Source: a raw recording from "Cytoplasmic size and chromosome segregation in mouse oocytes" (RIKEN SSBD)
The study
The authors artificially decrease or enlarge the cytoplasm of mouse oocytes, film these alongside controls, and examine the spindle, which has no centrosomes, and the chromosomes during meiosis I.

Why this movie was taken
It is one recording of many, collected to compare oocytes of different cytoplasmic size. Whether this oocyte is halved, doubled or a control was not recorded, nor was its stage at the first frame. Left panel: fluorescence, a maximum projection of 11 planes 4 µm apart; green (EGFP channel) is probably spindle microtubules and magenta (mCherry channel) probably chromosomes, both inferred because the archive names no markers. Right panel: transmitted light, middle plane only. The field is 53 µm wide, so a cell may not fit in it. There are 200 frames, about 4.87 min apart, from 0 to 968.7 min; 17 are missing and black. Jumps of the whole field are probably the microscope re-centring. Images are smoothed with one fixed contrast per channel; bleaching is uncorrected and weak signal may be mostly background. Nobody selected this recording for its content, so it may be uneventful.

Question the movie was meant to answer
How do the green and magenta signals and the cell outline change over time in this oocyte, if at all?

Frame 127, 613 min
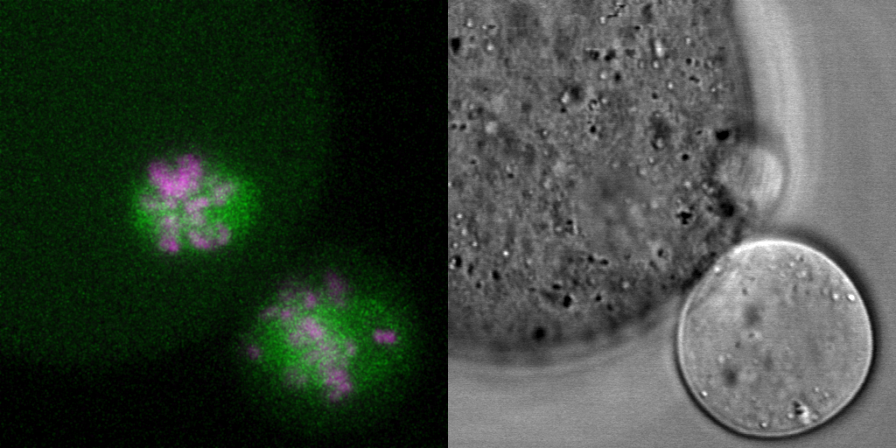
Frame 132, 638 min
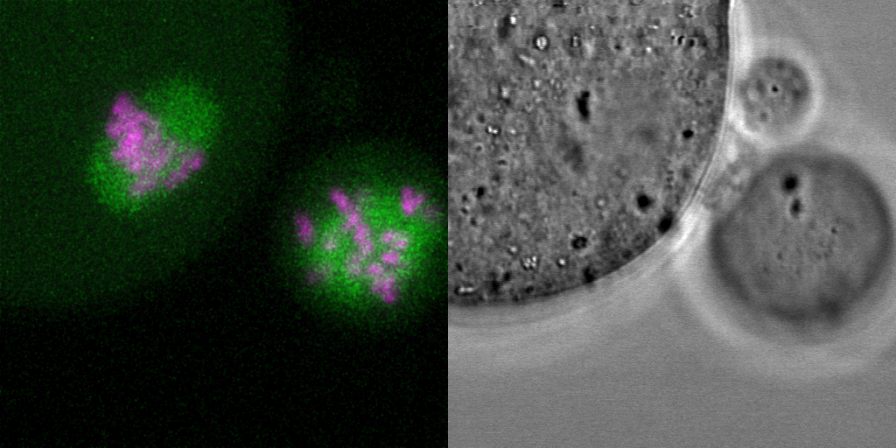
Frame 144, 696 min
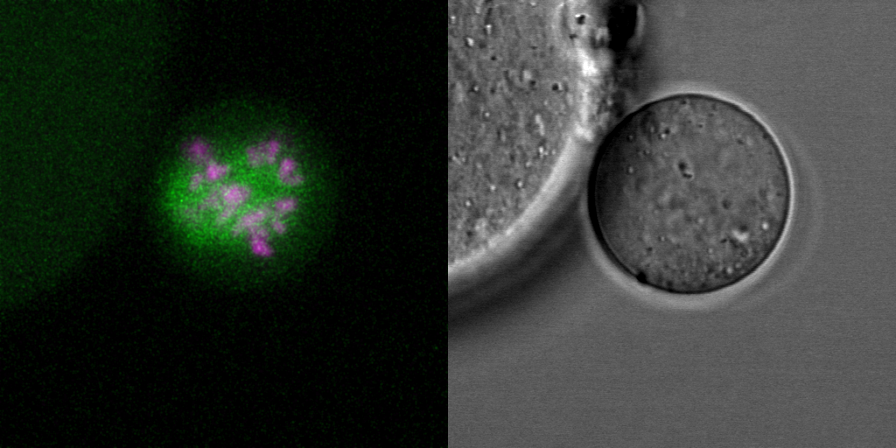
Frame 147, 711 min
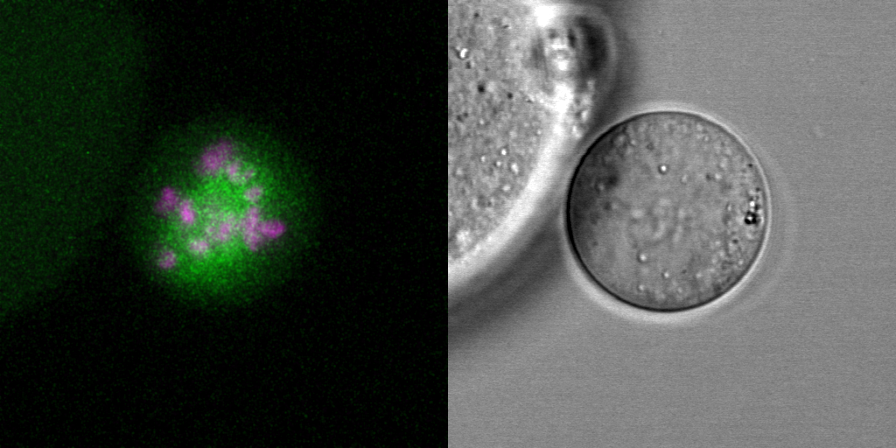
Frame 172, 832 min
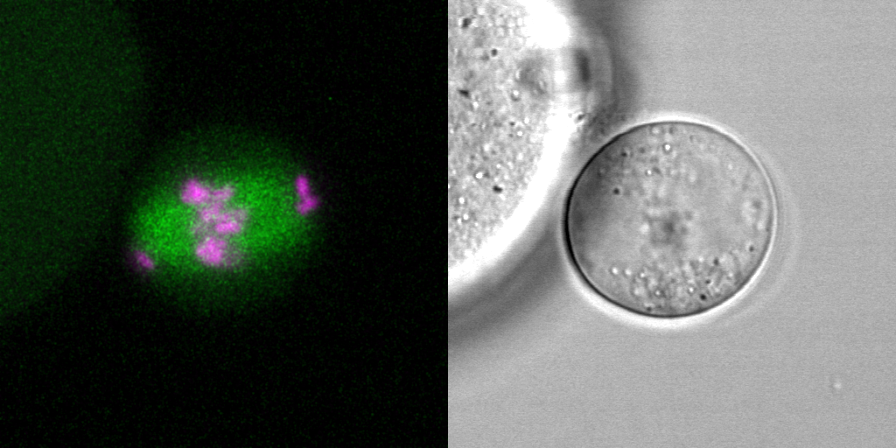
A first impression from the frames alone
The polar body builds a spindle at least as long as the oocyte's, in roughly a tenth of the volume. Seen: the polar body is about 23-24 µm across, yet its bipolar spindle is about 20-21 µm long and nearly spans the cell. The oocyte's meiosis II spindle, in a cell of about 55 µm, measured 17-19 µm at 638 min before leaving view; the meiosis I spindle was about 24 µm. Established: in many embryos spindle length falls with cell volume when cytoplasmic components are limiting. Inference: the polar body probably inherited more spindle material than its volume share, because a large part of the meiosis I midzone lay on its side, or spindle length here is set by chromatin and motors and capped only by the cortex. Two sister cells of very different size sharing one cytoplasmic history form an internal test of the study's size question.

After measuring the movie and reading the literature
Big polar body builds an oocyte-length spindle
In one pair of neighbouring mouse cells followed long enough, the spindle in the small cell thrown off by one oocyte was as long as the mature meiosis II spindle in the other oocyte, and two true sister pairs hint at the same but were lost from view too early.

What could not be tested comes first: no sister pair is seen with both meiosis II spindles mature, lengths are from 2D projections, and neither mechanism proposed by the first reader can be tested here.

After meiosis I this oocyte and its large intact polar body both start a second division. The polar body is 21-25 µm wide, the oocyte about 57 µm, a volume ratio of about 1/12 to 1/20. Until frame 134 the oocyte's spindle is the longer (polar body longer in 1 of 6 frames). From frame 135 the polar body's is longer in 3 of 3 clean frames, 19.6 against 14.6 µm, and in 8 of 8 if edge-cut frames are counted. A strict 70% contour reverses this by cutting the polar body spindle at its plate. Once the oocyte has left view, the polar body spindle stays near 18 µm for four hours.

The decisive comparison is in other3, where a neighbour's polar body sits beside an oocyte followed to maturity. The length ratio falls from 1.23 to 1.01 as the oocyte's spindle grows, and is 1.00 when the two are compared at equal age (9 of 18 frames each way). So early comparison overstates the polar body. In other4, true sisters, the clean frames split 4 of 8 (ratio 0.99), with the oocyte again lost early. In other2 the polar body is crumpled and its label may show cell shape; other3's own polar body condensed. A clear bipolar spindle formed in 3 of 5 polar bodies.

Seen, then: equal length in 1 of 1 mature pair, not sisters; two sister pairs compatible with it. Not supported: that the polar body's spindle is reliably longer. Contrary to simple equality, projected spindle signal remains 1.2 times higher in the polar body in other3, and about 2 times in the main movie. A maximum projection does not sum signal through depth and could produce this; tilt could shorten either spindle. Projection is unlikely to create the age-matched equality, which holds at three contours.

Cause is inference. Midzone inheritance is weak: the polar body's spindle signal starts at 0.6 of the oocyte's in the main movie, though other4 shows the opposite (3.4). Length set by chromatin or shared cytoplasmic composition fits, untested.

The nearest paper opened, PMC4728387, already concludes that volume does not set meiotic spindle size in mouse and pig oocytes. What remains is the polar body comparison, on one mature pair. I could not read the source paper beyond its abstract. Raw z-stacks of sister pairs followed to maturity would settle it.

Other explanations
1. Tilt or immaturity hides a clearly longer oocyte spindle in the sister pairs: about 0.15. For: both sister oocytes left view about 3 h after anaphase I, and other3's oocyte spindle was only 12-14 µm at a comparable early stage. Against: other3 at maturity, not sisters.
2. PB spindle truly longer or larger than its oocyte's: about 0.15. For: main 1.29 and signal ratio 2.12; signal excess in every movie at half maximum from the time the PB spindle is formed. Against: equal age-matched length in other3; other4 clean ratio 0.99.
3. Extra material inherited from the MI midzone (a possible cause of 2, also compatible with equality): about 0.1 as the main cause. For: more midzone on the PB side and early spindle signal ratio 3.4 at frame 105 in other4; raised early free label there (1.19) and in main (1.39, then 1.07-1.22). Against: main PB spindle signal starts at about 0.6 of the oocyte's. Not testable without photoconversion.
4. Projection or contour artefact: under 0.1 for length in other3, where three contours agree; larger for signal and for the main movie, where the 70% contour fails.

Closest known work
Nearest: PMC4728387, passages read. Mouse-pig nucleus exchange; concludes that ooplasmic components, not cytoplasmic volume, set meiotic spindle size. Same: spindle size not following volume. Differs: comparison across species, no polar body measured. Left as new: a polar body spindle compared with an oocyte MII spindle, equal in 1 of 1 mature pair.
PMC4074394, passages read: DMSO gives MII oocytes with large polar bodies or two cell-like halves; both halves extrude a second polar body after sperm injection. No spindle length in the passages.
PMC3256179, passages read: raised cAMP gives two similar-sized cells; no MII spindle scaling in the passages.
PMC7253481, passages read: same laboratory, EGFP-Map4 and H2B-mCherry, rapid MII spindle reformation.
PMC6680117, passages read: timing of prometaphase II; calls the first polar body deteriorating.
PMC8774166 and PMC12800424, searched inside: no relevant match.

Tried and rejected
Transmitted-light circle fits were wrong in most frames. Green circles at main frames 136-140 (25-30 µm) and other3 oocyte circles (49-74 µm) were rejected, so no volume ratio is given for other3; main free-label ratios 0.60-0.74 from those circles were also rejected. A check gave no output and was replaced by checks. Total PB signal (14,000 rising to 24,000 or more) is not used as a conservation test. Corrected after checking: the signal ratios of 2.1-2.5 I first quoted to frame 140 included edge-cut oocyte frames; the other3 free-label ratio is not a depletion test; the other2 PB did give a length, now reported.

